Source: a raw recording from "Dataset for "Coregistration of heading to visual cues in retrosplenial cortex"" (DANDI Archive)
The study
Awake mice are head-fixed under a two-photon microscope in a round, air-floated chamber with visual cues on its wall. Calcium activity is imaged through a cranial window in posterior dysgranular retrosplenial cortex, in local excitatory neurons or in incoming axons, to ask how the sense of heading relates to visual landmarks.

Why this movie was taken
It is one of many recordings, not selected for its content. Female mouse SKKS093 (TITL-GCaMP6s; AAV-Syn-GCaMP6s in the anterodorsal thalamic nucleus). GCaMP6s-labelled axons from that nucleus brighten when calcium rises; stray labelled cell bodies or dendrites may also show. A motor turns wall and floor around the mouse (first rotation block, lit according to the protocol; cue positions not recorded). Heading starts at 70° and increases about 20° per second; full turns end at 18.5, 36.8 and 55.0 s. Left: fluorescence, fixed contrast. Right: dF/F against each pixel's 25th percentile in the clip, lightly smoothed, dim pixels damped. 150 frames, 0 to 59.6 s, 0.4 s apart, each averaging 4 raw frames (timed at 10 frames/s; the file states about 20). 1.09 µm per pixel; central crop. Sideways motion is corrected; focus shifts remain and can change the whole field.

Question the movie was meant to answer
Does calcium activity in these axons vary with heading relative to the chamber, and if so, where and when in each turn?

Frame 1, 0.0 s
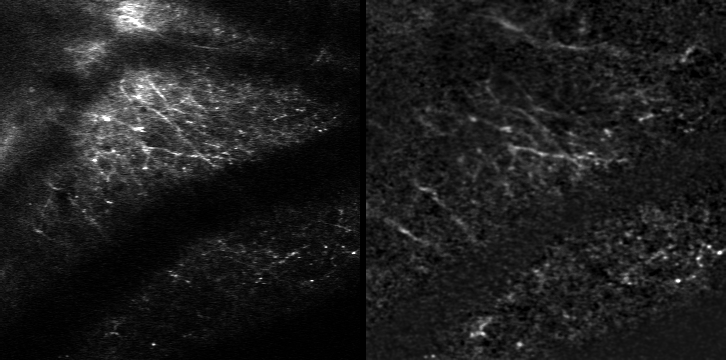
Axons from the anterodorsal thalamus are bringing heading information into the superficial retrosplenial cortex, and at this moment a few of them, or nearby processes, hold raised calcium. In other work, many anterodorsal neurons fire only when the head points in one preferred direction, and the population acts as a compass, updated by vestibular and self-motion signals and anchored by landmarks. Here the head is fixed while wall and floor turn, so vision must supply most of the change in heading, though the moving floor under the paws may add cues. Spikes reaching an axon open calcium channels, above all at boutons, and GCaMP6s brightens. Its decay of about a second or more would smear tuning over tens of degrees at 20° per second.

Blood vessels probably cast the broad dark bands between patches of labelled neuropil. At a heading of about 70°, a long branched process in the main patch is above its baseline along much of its length, together with thinner strands and bright puncta, probably boutons, across the large vessel. Most neuropil is near baseline. The continuous, branching processes could be axons or stray dendrites. One frame cannot show tuning; that needs the same structures to brighten at the same heading in successive turns.

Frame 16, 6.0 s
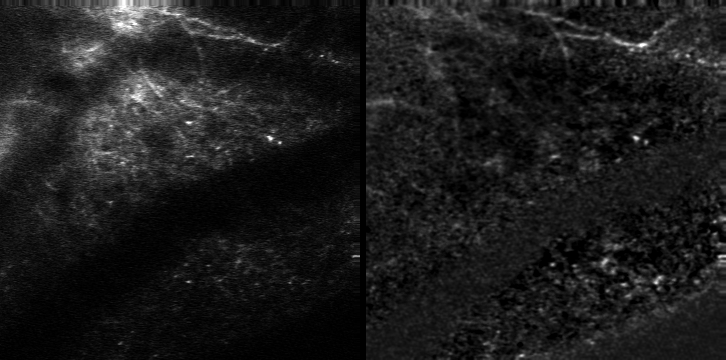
The long process in the main patch probably clears its calcium first, and the brain moves in depth only later, as heading goes from 70° to about 190°. The process fades along its length by 1.6 s, with a time constant near 1.5 s that suits GCaMP6s decay, while the resting texture around it changes little. A curved process along the patch's upper margin is bright at 1.6 s (about 100°) and dim by 2.4 s. After about 4 s the texture changes more, and by 6 s it matches the start clearly less well, at the same time as a large sideways correction. In other head-fixed mice, axial shifts of several micrometres make boutons brighten or dim (PMC7318612). A branched process along the upper vessel, faint at 4.8 s and strong at 6 s, emerges during this shift, so focus and calcium cannot be separated for it.

A pair of puncta at the edge of the large vessel stays in place from about 3 s, dips near 5 s and is brightest at 6 s. They are perhaps boutons on one active axon, but the same shift affects them. Whether they return near 190° next turn will test tuning.

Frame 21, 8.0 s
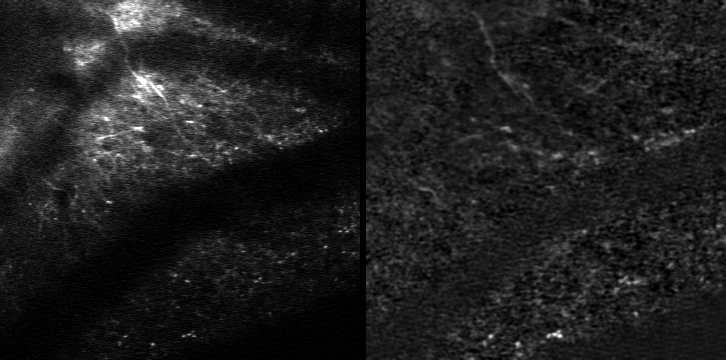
The cortex is probably settling back toward its earlier depth, so different axons enter the focal plane as heading moves from about 190° to 230°. By 8 s the resting texture resembles the first frame again, better than it did at 6 s. From 6.8 s, short processes and fine puncta sharpen together across the main patch, while the branched process along the upper vessel dims and is nearly lost by 8 s. Another thin process bridging the upper vessel becomes clear from 7.2 s. Such simultaneous exchange fits tissue movement better than many axons changing their firing at once.

The long process that was bright at 0 s reappears in the same place at 7.2 to 7.6 s, more weakly. It was bright near 70° and is now bright near 215°, so it shows no single preferred heading, although the return of focus may be what reveals it.

The pair of puncta at the large vessel's edge peaks near 6.4 s, is still bright at 6.8 s after much of the refocusing, then fades by 8 s. That lag is compatible with calcium clearing from boutons, although continuing drift could also remove them.

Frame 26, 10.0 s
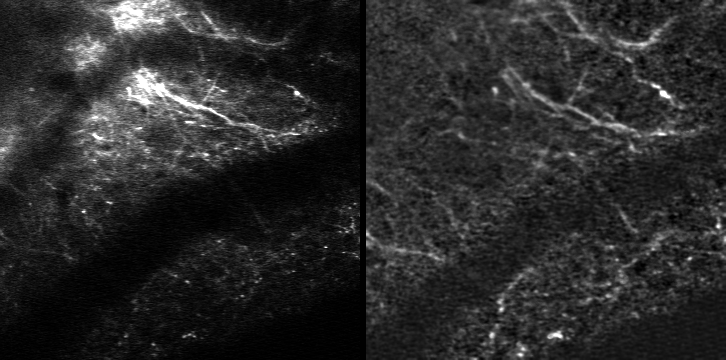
Several neurites gain signal while the cortex holds a fairly steady depth, so calcium probably contributes much of the change as heading goes from about 230° to 265°. The resting texture away from the bright fibres alters no more than usual over these 2 s. The branched process along the upper vessel returns from 8.4 s. Paired processes in the main patch become visible farther and farther along their length between 8.8 and 9.6 s. An action potential would cross this distance in far less than one frame, so that slow lengthening suggests some oblique fibres tilting into focus, or fibres activating one after another. At 10 s a long branched process rises sharply, together with the neuropil across the whole field, so a shared increase in input or arousal is possible. It lies farther from the large vessel than the process seen at about 70° and is a different neurite.

A varicosity on a thin beaded process at the patch's far end brightens abruptly at 8.8 s (about 240°) and peaks near 9.6 s. It may be an active bouton and needs checking near 240 to 260° next turn.

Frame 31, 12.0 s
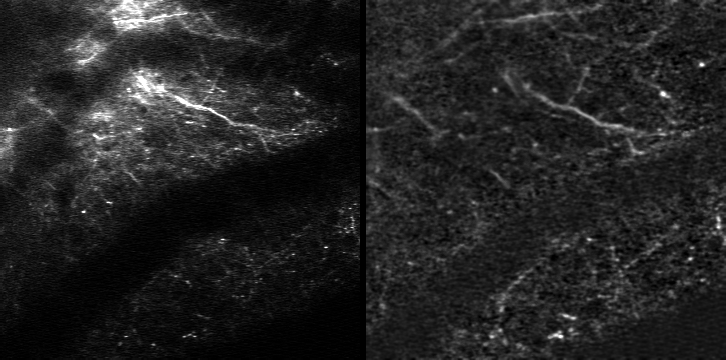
A branched neurite fires a strong calcium event and then clears it, as heading goes from about 265° to 305°. At 10.4 s the long process, its side branch and its short terminal fork are at their brightest, as are unconnected fibres across the large vessel and in the far part of the patch, while neuropil across the field is also raised. From 10.8 s the process dims in place with a time constant near 2 s, as GCaMP6s can, and the resting texture around it stays as stable as usual. The rise of scattered fibres and neuropil together suggests activity shared by many cells, perhaps with arousal or movement, although a brief focus change at the peak remains possible. A straight process over the upper vessel and another beside the main patch emerge gradually.

The varicosity has lost about half its signal between 9.6 and 12 s, while the thin process carrying it fades. Its slow decay could follow one calcium event near 240 to 260°, so its persistence does not by itself argue against tuning. A second punctum nearby appears at 11.2 s and persists, making it a candidate to check near 290° next turn.

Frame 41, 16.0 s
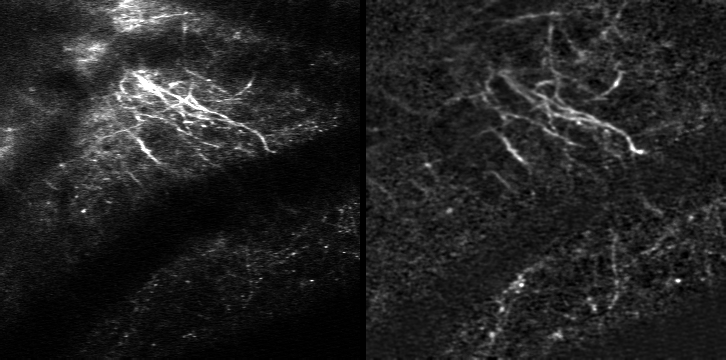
One set of neurites clears its calcium and another lights up, with little sign of a depth change, as heading goes from about 305° through north to about 25°. The long process continues its exponential fade, loses its side branch by 12.8 s and is nearly gone by 14 s. Both puncta in the far part of the patch fade over the same period, also at a pace that calcium clearance allows. A looped process and a beaded one emerge at 14 s, and a hook-ended process rises abruptly by 14.8 s.

Between 15.2 and 16 s many crossing processes brighten, with a curved one near the upper vessel, and beaded fibres strengthen across the large vessel. The resting texture between them is unusually stable at that moment, so shared calcium is the better explanation, although small drift could help. The branches converging at one end of the patch could be an axon bundle or a stray dendritic tuft.

A punctum across the large vessel rises from 13.2 s, is bright by 14 s and stays so to 16 s, making it a candidate bouton to check near 345° to 20° next turn.

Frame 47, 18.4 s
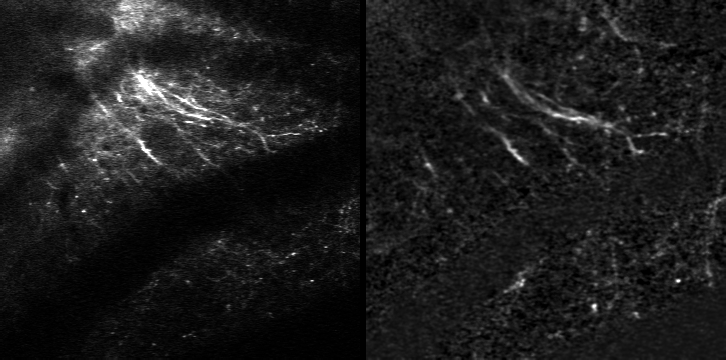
The neurites that lit up at 16 s now clear their calcium in place while others fire again, as heading goes from about 25° back to 70°. Looped, crossing and curved processes in the main patch are strong at 16.4 s and weaken over the next 2 s; the hook-ended process falls by nearly half without moving. The resting texture stays at least as stable as usual through the whole interval, so decay is a better explanation than sliding through focus. The converging fibres brighten anew near 18 s, and one short oblique process is bright at 16 s and again at 18 s, so it has two events within about 40° of turn. A thin beaded branch beside the hook-ended process emerges from 17.6 s.

The candidate bouton across the large vessel remains bright from 14 s through roughly 85° of turn. That argues against narrow tuning near north unless its axon fires repeatedly or clears calcium unusually slowly. A second punctum nearby peaks around 17.6 s and stays visible, making it a candidate to check near 45° to 70° next turn.

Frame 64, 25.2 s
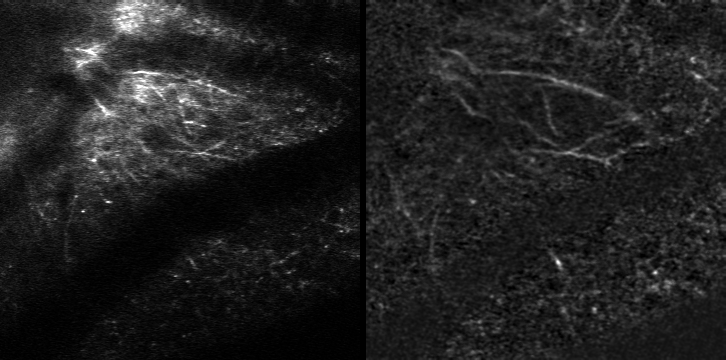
At least one labelled cell fires a clear calcium event at stable focus as heading goes from about 70° to 205°. A straight process at the patch's edge, a long oblique one and a branched one by the upper vessel begin to rise at 20.0 s and are bright by 20.4 s (about 110°), while the surrounding puncta and neuropil stay the same. The straight and oblique processes then dim in place with almost identical time courses and a time constant near 2 s, as GCaMP6s does. They may be parts of one cell, perhaps a stray dendrite, though two cells driven together are possible. Nothing comparable appeared near 110° in the first turn.

At 22.4 to 22.8 s (about 150 to 160°) a thin oblique fibre lights briefly across the large vessel. From 23.6 s a branched, X-shaped fibre brightens in the patch, and by 25.2 s a curved process along its upper margin. That curved process coincides with the one bright at 1.6 s, near 100°, so it has returned about 100° later in the turn and shows no fixed preferred heading.

A punctum near the large vessel rises slightly, but I cannot match it to the 6 s pair.

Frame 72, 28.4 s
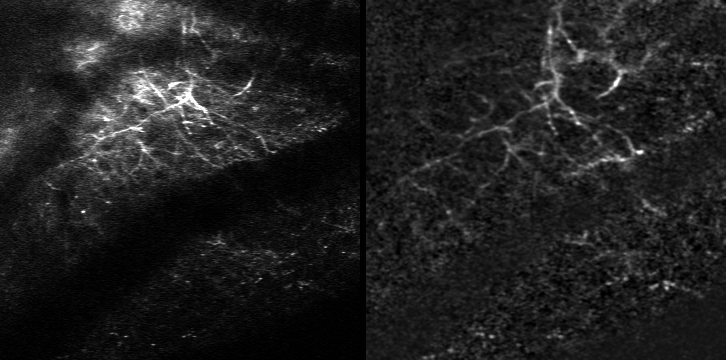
A much-branched set of neurites, possibly including a stray dendritic tuft, lights up late in this interval as heading goes from about 205° to 270°. By 25.6 s the branched fibre of 25.2 s is fading, and a short oblique process that was bright at 16 to 18 s (25 to 70°) is bright again, now near 220°. Several separate short segments are bright from 26.4 to 27.2 s, while a thin fibre crosses the upper vessel.

At 28 s a thick stem with branches radiating from a junction rises sharply, filling in further by 28.4 s. The resting texture changes no more than usual, so shared calcium is probably the main cause, although the quick loss of some short segments leaves room for a little drift.

The stem, the curved process beside it and several crossing branches coincide with the tangle seen at 16.4 s, when heading was near 30°. The same neurites have therefore been active at headings about 120° apart. The long branched process of 10 s also stood out near 265°, but it follows a different course.

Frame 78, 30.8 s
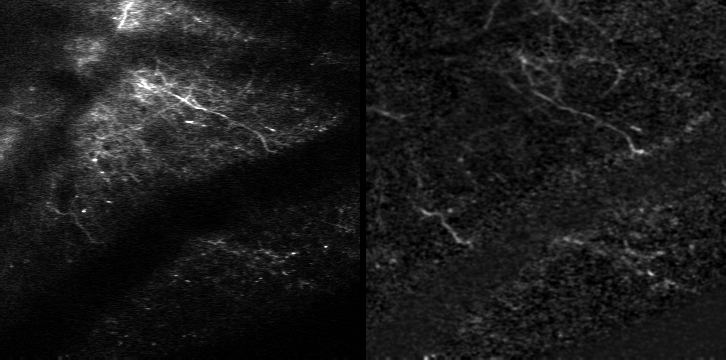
One long, branched neurite gives a calcium-like rise and decay as heading goes from about 270° to 315°. It is already part of the tangle at 28.4 s, brightens to its hooked tip at the large vessel by 29.2 s, then dims together over about 1.6 s without moving, at a pace compatible with GCaMP6s decay. The stem of the 28.4 s arbor peaks earlier and has already fallen by half when the tip is still near its maximum, so stem and hooked neurite probably belong to different cells that cross. Some depth drift may contribute late in the interval: a short straight fibre comes and goes around 29.6 s, and the texture changes slightly more than usual.

This neurite coincides, tip included, with the hook-ended process that was bright from 15 to 18 s in the first turn, at headings from about 0 to 60°. It now peaks near 285°, roughly a quarter-turn or more away, which argues against one fixed preferred heading. It is not the fork-tipped long process of 10.4 s, which ran a different course, so that neurite has not returned near 270° in this turn.

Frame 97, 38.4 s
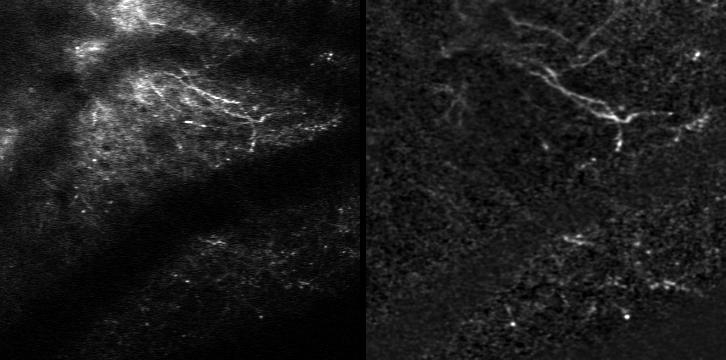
Successive neurites light up and fade as heading goes from about 315° through north to 105°, and the second turn closes with more evidence against fixed tuning. The hooked neurite stays in place and is faint at 32 s, extending its gradual, calcium-like decline. A beaded process above it is bright then, but both have largely faded by 33.2 s.

At 35.2 to 36 s (about 50°) thin branching fibres appear along the large vessel's edge. They coincide with the X-shaped fibre of 24 s, which was bright near 185°, so the same fibre has been active at headings more than 130° apart. From 36.8 s two near-parallel processes meeting at a junction rise within a few frames, with branches onward and toward the vessel, and hold their strength to 38.4 s. The resting texture shows no more than ordinary change as they rise, so calcium probably contributes.

Clustered puncta at the patch's tip, probably boutons, strengthen from 32.4 s and persist through roughly 100° of turn. That argues against narrow tuning unless several axons with different preferences contribute.

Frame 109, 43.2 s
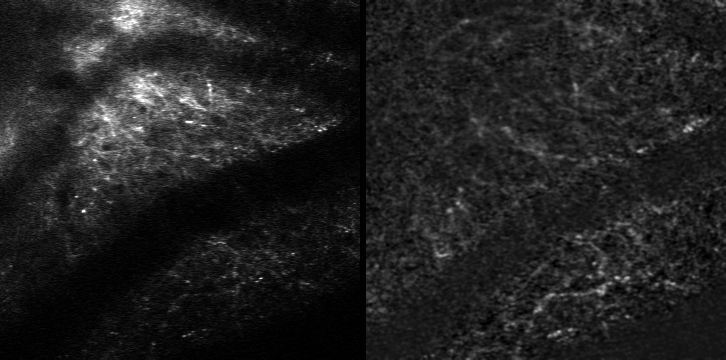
Labelled neurites have a brief calcium event at stable focus as heading goes from about 105° to 200°. The near-parallel processes of 38.4 s gain neighbouring strands by 39.2 s and dim gradually in place, as clearing calcium would. At 40.4 s (about 145°) a thick process forking at the large vessel's edge, a process farther along that edge and an oblique fibre across the vessel begin to rise together; they peak at 40.8 s and decay over about 1.6 s. Their time courses are nearly identical, while puncta and neuropil around them change little. They are probably branches of one cell, or cells driven together, and their thickness suggests stray dendrites.

The fork lies apart from the processes of 20.8 s and is a different structure. The oblique fibre across the vessel, however, coincides with one that lit weakly at 22.4 to 22.8 s, again at about 150 to 160°. It is the best candidate so far for activity at a repeated heading, though the fork did not light with it then, and no such fibre was seen at this heading in the first turn.

By 43.2 s another thin fibre emerges across the vessel. The puncta at the patch's tip persist, again without narrow tuning.

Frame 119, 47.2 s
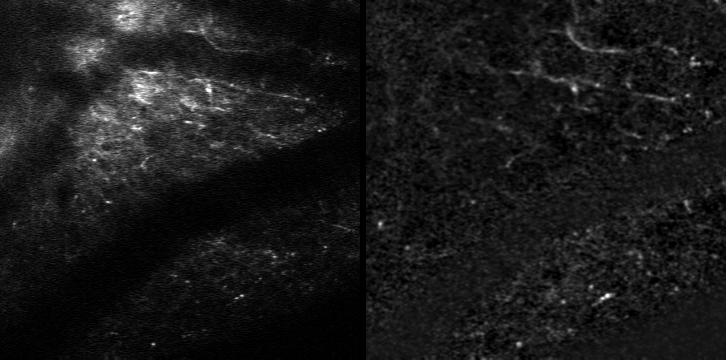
Several neurites probably fire a calcium event just after 45.2 s, with little change of depth, as heading goes from about 200° to 280°. Until then a thin beaded fibre along the large vessel's edge becomes more continuous and fades, while a curved fibre strengthens across the vessel. At 45.6 s (about 245°) a long process along the patch's upper margin jumps from near baseline to full brightness, with others over the upper vessel and elsewhere. The resting texture stays as stable as usual across this step, and the long process then dims in place with a time constant near 1.5 s, as GCaMP6s allows. A kinked process over the upper vessel, faintly lit at 42 s, follows at 46.0 to 46.4 s. A short stub beside the long process was already bright before the event, so it is probably a separate fibre.

The upper-margin process coincides with the beaded one bright at 32 s, near 340°, and not with the long neurites seen near 270° in the two earlier turns. Long processes standing out near 250 to 285° in each turn are therefore different neurites, which is no evidence for tuning. The puncta at the patch's tip weaken gradually from 45.6 s.

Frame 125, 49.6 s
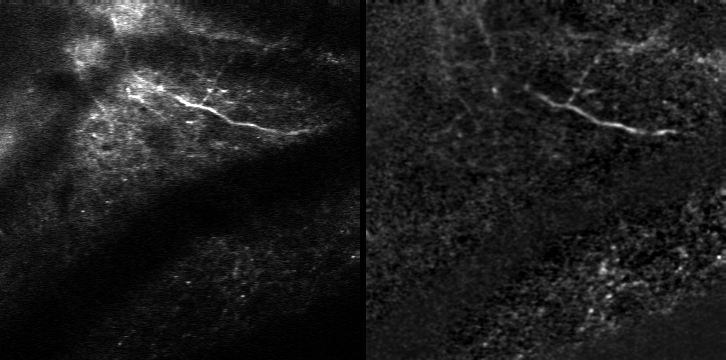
A long neurite with a side branch lights up as heading passes about 300°, as the cortex returns from a brief depth excursion and probably with a calcium rise on top. The resting texture changes abruptly at 47.6 s and recovers by 48.8 s. The trunk and branch are absent at 48.0 s, appear together at 48.4 s, are strongest by 48.8 s (about 310°), and the trunk stays bright in place to 49.6 s. Shared calcium could light one branching cell this way, but fibres across the large vessel and at the patch's far end emerge over the same frames, while the kinked process fades. The upper-margin process drops within one frame at 47.6 s, which fits the depth excursion better than GCaMP6s decay, and the kinked one rebrightens then.

Trunk and side branch coincide exactly with the side-branched process of the first turn, which peaked at 10.4 s (about 275°). The same neurite has thus returned about 35° later in the third turn, and it did not light at these headings in the second. That is weak evidence at best for a preferred heading near 275 to 310°.

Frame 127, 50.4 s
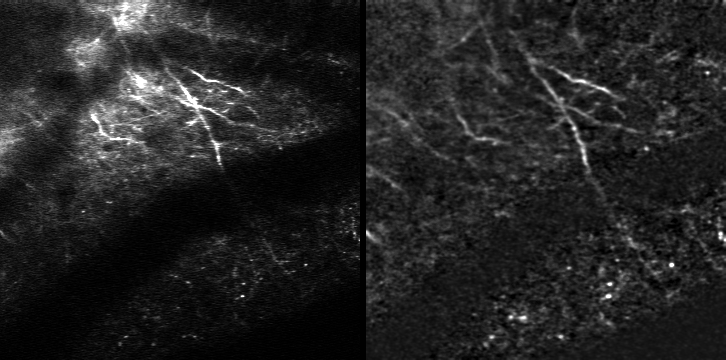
The cortex probably shifts depth again as heading goes from about 320° to 340°, exchanging one set of fibres for another. A steep process appears across the long neurite at 50.0 s and by 50.4 s is brighter and traceable, dimly, over the large vessel to its far side. A separate fibre above it, a bent one at the other end of the patch and faint fibres beyond the patch strengthen over the same frames. Calcium may add to the brightest, but this spread favours refocusing. The steep process is probably a separate crossing fibre, since it was absent while the trunk was bright.

The long neurite dims unevenly, losing its far end while its middle stays visible, as expected of an oblique fibre leaving focus; shared calcium clearance should dim it more uniformly.

Several puncta across the large vessel, probably boutons, also brighten. The first-turn candidate there was bright from about 345°, but I cannot match it, and they emerge during this same shift.

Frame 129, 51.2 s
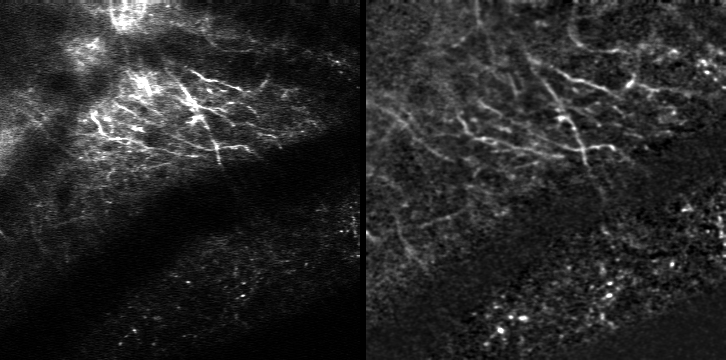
The cortex probably keeps sliding through focus as heading goes from about 340° to 355°, bringing a mesh of finer fibres into view. By 50.8 s a thin fibre crosses the steep process near the large vessel, and a short thick segment with a thin neighbour appears at the far end of the patch. By 51.2 s more crossing fibres fill the rest of the patch, and others emerge over the upper vessel and beyond the patch. Unconnected fibres emerging across the field favour refocusing, and the neuropil also brightens broadly, so shared calcium activity probably adds to it.

The steep process and the fibre above it rose in the same frames and now dim by the same fraction, about a fifth to a quarter from 50.4 to 51.2 s. Matching time courses suggest one neurite, or two driven together, clearing calcium.

Some puncta across the vessel persist while others nearby brighten, so boutons there still show no clear common rise.

Many crossing processes also appeared near 5 to 20° in the first turn, but they follow different paths, so these are not the same fibres returning.

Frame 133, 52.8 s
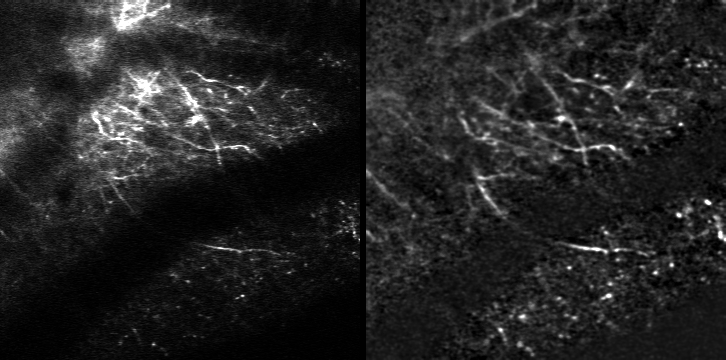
The steep process and the fibre above it have another calcium-like rise and decay as heading goes from about 355° to 25°. Both brighten again at 51.6 s, then dim in place and in step until 52.8 s, while the resting texture between the bright fibres changes no more than usual. The fibre above seems to meet the upper end of the steep process at 51.6 to 52.0 s, so they are probably branches of one neurite. A swelling along the steep process, perhaps a varicosity or branch point, loses less signal than the shaft, as a thicker or more slowly clearing structure would.

The focal plane has probably settled at a new depth, so calcium is now the simpler account. A forked process at the patch's edge and a thin fibre across the large vessel rise abruptly at 52.0 to 52.4 s, and the thin fibre is already dimming at 52.8 s. The fibre crossing the steep process stays bright, so it follows a different time course.

Fibres also strengthened across the vessel near 5 to 20° in the first turn, but I cannot match them.

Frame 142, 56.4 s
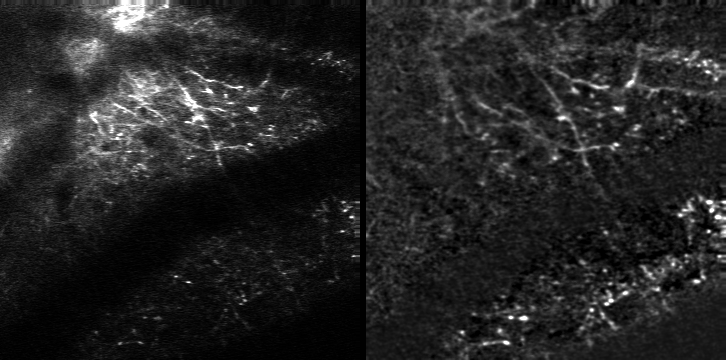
The steep neurite and the fibre above it fire two more shared calcium events as the third turn closes, with heading going from about 25° to 100°. Both jump at 53.6 s (about 45°), dim by 54.4 s, jump again along their whole length at 55.2 s (about 75°), then dim in place by 56.4 s at a pace GCaMP6s decay allows. Their time courses are almost identical, while the resting texture stays stable and several nearby puncta change much less, which fits branches of one neurite. The neuropil brightens with each event and the crossing fibre joins the second, so activity shared across cells, perhaps with movement or arousal, is also likely.

Having brightened near 340°, 5°, 45° and 75°, this neurite shows no single narrow preferred heading within this turn.

The thin fibre across the large vessel nearly vanishes by 53.6 s; its decline over about 1.2 s is quick but could be the clearance of a small calcium event. Clustered puncta across the vessel, probably boutons, stay bright from 53.6 s through more than 50° of turn, so they show no narrow tuning either.

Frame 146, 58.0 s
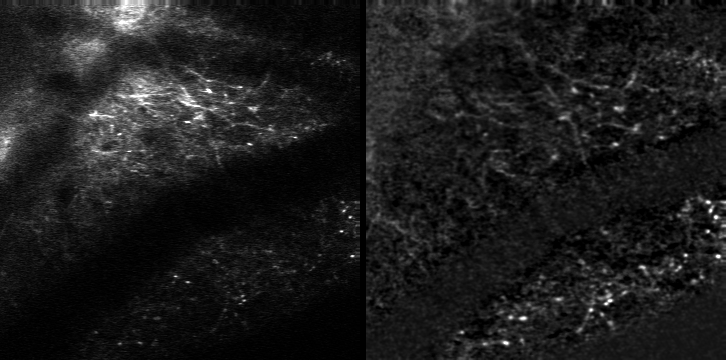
The steep neurite and the fibre above it probably lose their calcium signal as heading goes from about 100° to 135°, while the cortex may also shift slightly in depth. Both dim by 56.8 s, and by 57.2 s the steep one is almost gone although its swelling and several puncta, possibly boutons, stay visible. Decay from 55.2 s fits GCaMP6s, but the crossing fibre fades over the same frames, and the resting texture changes a little more than usual.

By 58.0 s parts of both processes are faintly back, by about the same amount, while the crossing fibre is not. A small second calcium rise in one neurite is possible, though the patchy return also fits refocusing. A thin fibre now reaches a punctum that was already there. A process beyond the broad end of the patch appears at 57.2 s, lengthens, then fades by 58.0 s.

Near 110 to 120°, where straight and oblique processes were suddenly bright in the second turn, the main patch's long processes are instead at their faintest, which gives no support for tuning there.

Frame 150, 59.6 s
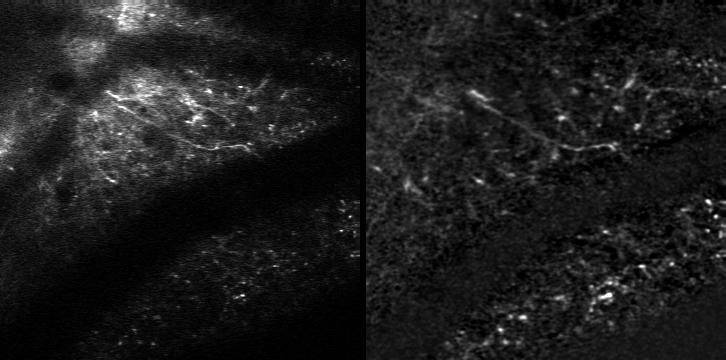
The fibre that crossed the steep neurite brightens again, this time along a greater length, as heading goes from about 135° to 165°. It appears in pieces at 58.4 s, becomes continuous from the broad end of the patch to the large vessel's edge by 59.2 s, and stays in place at 59.6 s. Its stretch near the vessel coincides with the crossing fibre that was bright at 52.4 s and 55.2 s. The resting texture changes no more than usual, so a calcium rise is plausible; the uneven filling and a punctum appearing toward the vessel by 59.2 s leave room for some refocusing. The steep neurite and the fibre above it stay faint, while the steep neurite's swelling stays bright, as a thicker or more slowly clearing structure would.

This fibre has now been bright near 20°, 75° and 155°, so it has no single preferred heading. It is neither the forked process of 40.8 s, which was bright near 150° in the third turn, nor the hooked neurite seen near 285° in the second. The clip therefore ends without demonstrating heading tuning; it does not rule it out, because a few turns with changing focus give few clean comparisons.

